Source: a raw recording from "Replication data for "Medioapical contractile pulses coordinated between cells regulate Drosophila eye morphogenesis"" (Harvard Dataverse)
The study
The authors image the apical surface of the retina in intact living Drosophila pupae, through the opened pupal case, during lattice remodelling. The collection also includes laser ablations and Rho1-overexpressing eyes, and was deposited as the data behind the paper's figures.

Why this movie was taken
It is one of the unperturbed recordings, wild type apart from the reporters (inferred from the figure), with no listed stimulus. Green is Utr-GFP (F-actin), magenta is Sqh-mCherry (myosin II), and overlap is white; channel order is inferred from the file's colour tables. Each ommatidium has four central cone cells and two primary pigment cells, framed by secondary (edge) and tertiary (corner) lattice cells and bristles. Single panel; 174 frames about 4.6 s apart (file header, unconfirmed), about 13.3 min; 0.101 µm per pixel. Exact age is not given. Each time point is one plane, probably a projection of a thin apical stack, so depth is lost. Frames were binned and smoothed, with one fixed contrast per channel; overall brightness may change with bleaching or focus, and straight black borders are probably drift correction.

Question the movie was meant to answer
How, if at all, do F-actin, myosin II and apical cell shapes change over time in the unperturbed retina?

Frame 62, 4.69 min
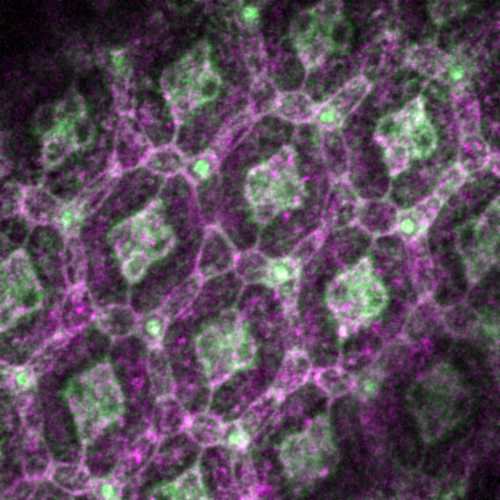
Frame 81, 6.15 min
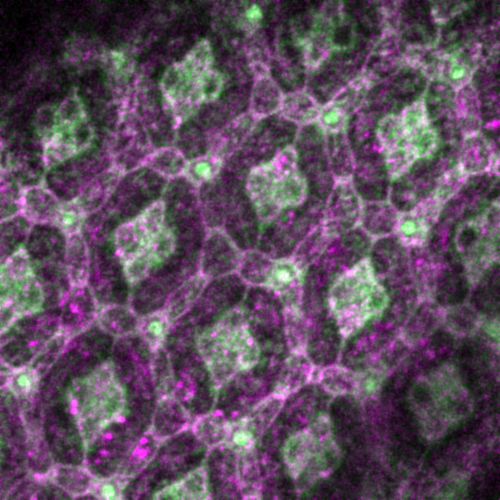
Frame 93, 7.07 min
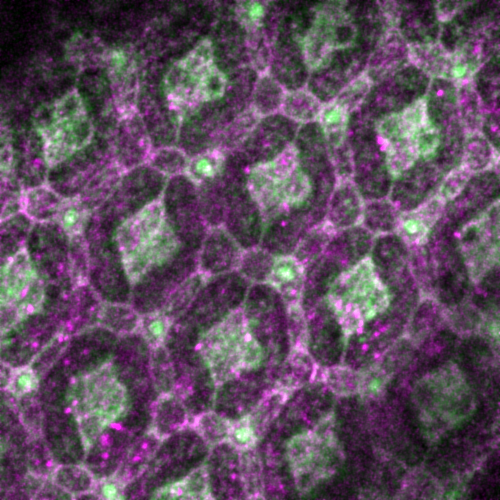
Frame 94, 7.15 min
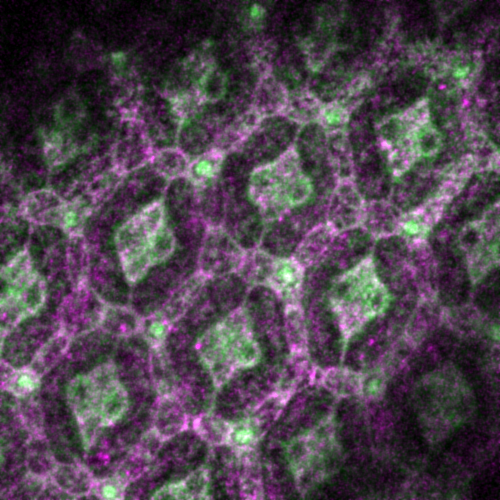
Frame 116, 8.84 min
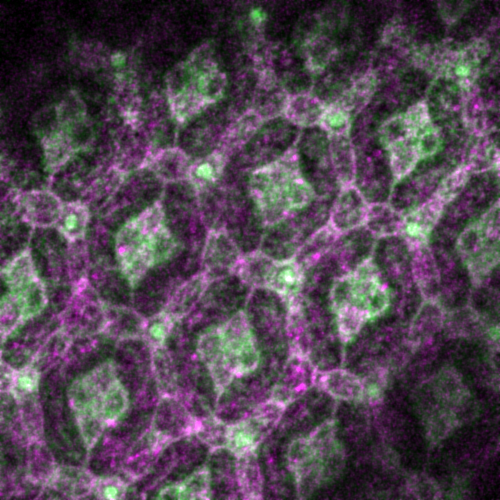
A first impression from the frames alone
Two parallel myosin bars flank one lattice contact for minutes, outlasting medial surges. Seen: one compact Sqh-mCherry patch resolves by about 4.7 min into two bars about 1 µm apart. The pair stays recognisable through several load-and-clear cycles of the corner cell's medial network and the focus jump, becoming irregular only near the end. The gap fits one bar in each cell behind the shared junction (inference). Two cells keeping matched bars while only one surges suggests a mechanically coupled contact pool with slower turnover than the medial pool. Other readings are two stacked structures merged by projection, or short sarcomere-like units in series.

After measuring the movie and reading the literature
Paired myosin bars at three lattice contacts
At three cell contacts in two normal living fly pupal eyes, myosin formed two parallel bars about one micrometre apart for roughly 7 to 12 minutes, but without depth or a junction marker it is not known which cell each bar belongs to.

What cannot be tested here comes first: no junction marker, depth, mosaic label, photobleaching or ablation is available for these contacts, so ownership of each bar, turnover and coupling stay open.

The retinal lattice is a net of small cells whose apical faces pulse with actomyosin. At one contact beside a bristle group the first reader saw a myosin patch become two bars. The pixels agree. The contact is mostly one band for 40 frames, splits over about 41-50, and is a pair in 33 of 33 and then 67 of 67 frames, 1.1-1.2 µm apart, and to the end of the movie. A blind field scan ranks it first in 4 of 4 later windows, though narrowly in the last.

It repeats: three contacts in two of two eyes. One Eye 2 pair is present from the start, draws together and gives way to an F-actin-rich contact; the other is mostly single, forks at about frames 31-37 and lasts to the end, ~12 min. Other strong contacts there show one bar, but I did not count them.

What are they? Two facing cortices set back from an opened apical contact is the simplest reading, at about 45%. The evidence is mixed. F-actin splits with myosin clearly in the main movie, weakly in Eye 2 left and not reliably in Eye 2 right. Even in the main movie it is a single averaged peak late on, while myosin stays paired. Only the main contact shows a gap capped at both ends. A sliver of a third cell remains possible.

Could the flattened stack produce it? Yes, in part. All three pairs lie towards dim, curved lower-right tissue. Local sharpness declines while the Eye 2 right pair appears and the left one fades, and dips about 10% at the main split. Against a pure projection effect, the main pair holds its spacing across the 93/94 jump and a range of sharpness. Averaging did not create it, because single-frame line profiles show it; display clipping (24-31% of bar pixels) can flatten intensity but not make a gap.

Two parts of the first interpretation are not established. The bars do not covary significantly, so coupling is unsupported. The pair outlasts five left-cell medial surges, but structural persistence is not slow molecular exchange; and the right bar falls as right-cell medial signal rises, so independence from the medial pool is not complete.

The source paper could not be opened; the record is silent. Set-back junctional myosin bundles are known in cultured cells (PMC6756789). A junction marker imaged in z would decide.

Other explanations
1) Projection or focus, about 30%: rims or levels of one tilted or cleft contact separate in a flattened stack. For: 3 of 3 pairs lie in the lower right near dim, curved tissue; around the Eye 2 right contact local sharpness falls steadily (8.4 at frame 31 to 6.4 at 40) while the pair appears; the Eye 2 left pair fades as local sharpness falls 9.9 to 8.5 at frames 19-24; the main split has a ~10% dip. Against: the main pair keeps its spacing over the 93/94 jump, and over local sharpness 6.2-8.9. A real cleft would overlap with the best explanation.
2) A thin cell or apical sliver between two separate borders, about 20%. For: F-actin ridges and caps in the main movie. Against: mostly single line earlier in 2 of 3 contacts; gap stays ~1 µm.
3) Sarcomere-like units in series in one cell, under 5%: one pair only, bars on opposite cell outlines.
4) Neighbour exchange, under 5%: in the main movie the neck persists, although its Sqh width drifts from 2.2 to 1.6-1.8 µm; not measured in Eye 2.
5) Noise or selection: main and Eye 2 left pairs stand far above the field; Eye 2 right less so (55.8 and 72.9).

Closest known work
Nearest opened: PMC6756789 (passages). In MDCK doublets NMIIA bundles run parallel to the junction, 1-2 µm from it, with NMIIB on a 200 nm-1 µm branched actin layer at the junction. Same: myosin bars set back from a contact. Differs: mammalian culture with junction markers; bars ~0.4-0.6 µm from the midline here if the junction lies midway (inferred), in a living fly eye. Left as new: the observed change from mostly one line to two (2 contacts) and the fading of a pair (1 contact).
PMC5443664 (opened, passages): fly retina MyoII at cone and primary contacts at 41 h; no paired lattice bars in the passages read.
PMC9489603, PMC10022687, PMC3142163: not opened, abstracts only.
The laboratory's other retina papers were searched for and not found; they may show junction-flanking myosin.

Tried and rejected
First draft said F-actin splits with the bars generally; a check limits this to one contact clearly and one weakly. First draft said neither fork coincides with focus change; a check shows slow local sharpness loss at the Eye 2 right fork and a small dip at the main fork. First draft said neck length is constant and the gap capped generally; the neck drifts and caps are clear in one contact. Search-and-average images sharpen pairs by selection and are not used as proof; a check bar centres come from the same search. Drift registration missed local motion, so kymographs use manual centres. Right bar versus right-cell medial signal is negative (r -0.54 and -0.23, p 0.02 each), several tests with clipped bars: this goes against full independence from medial signal and is unresolved. No claim that bristle-group contacts are preferred (3 pairs).

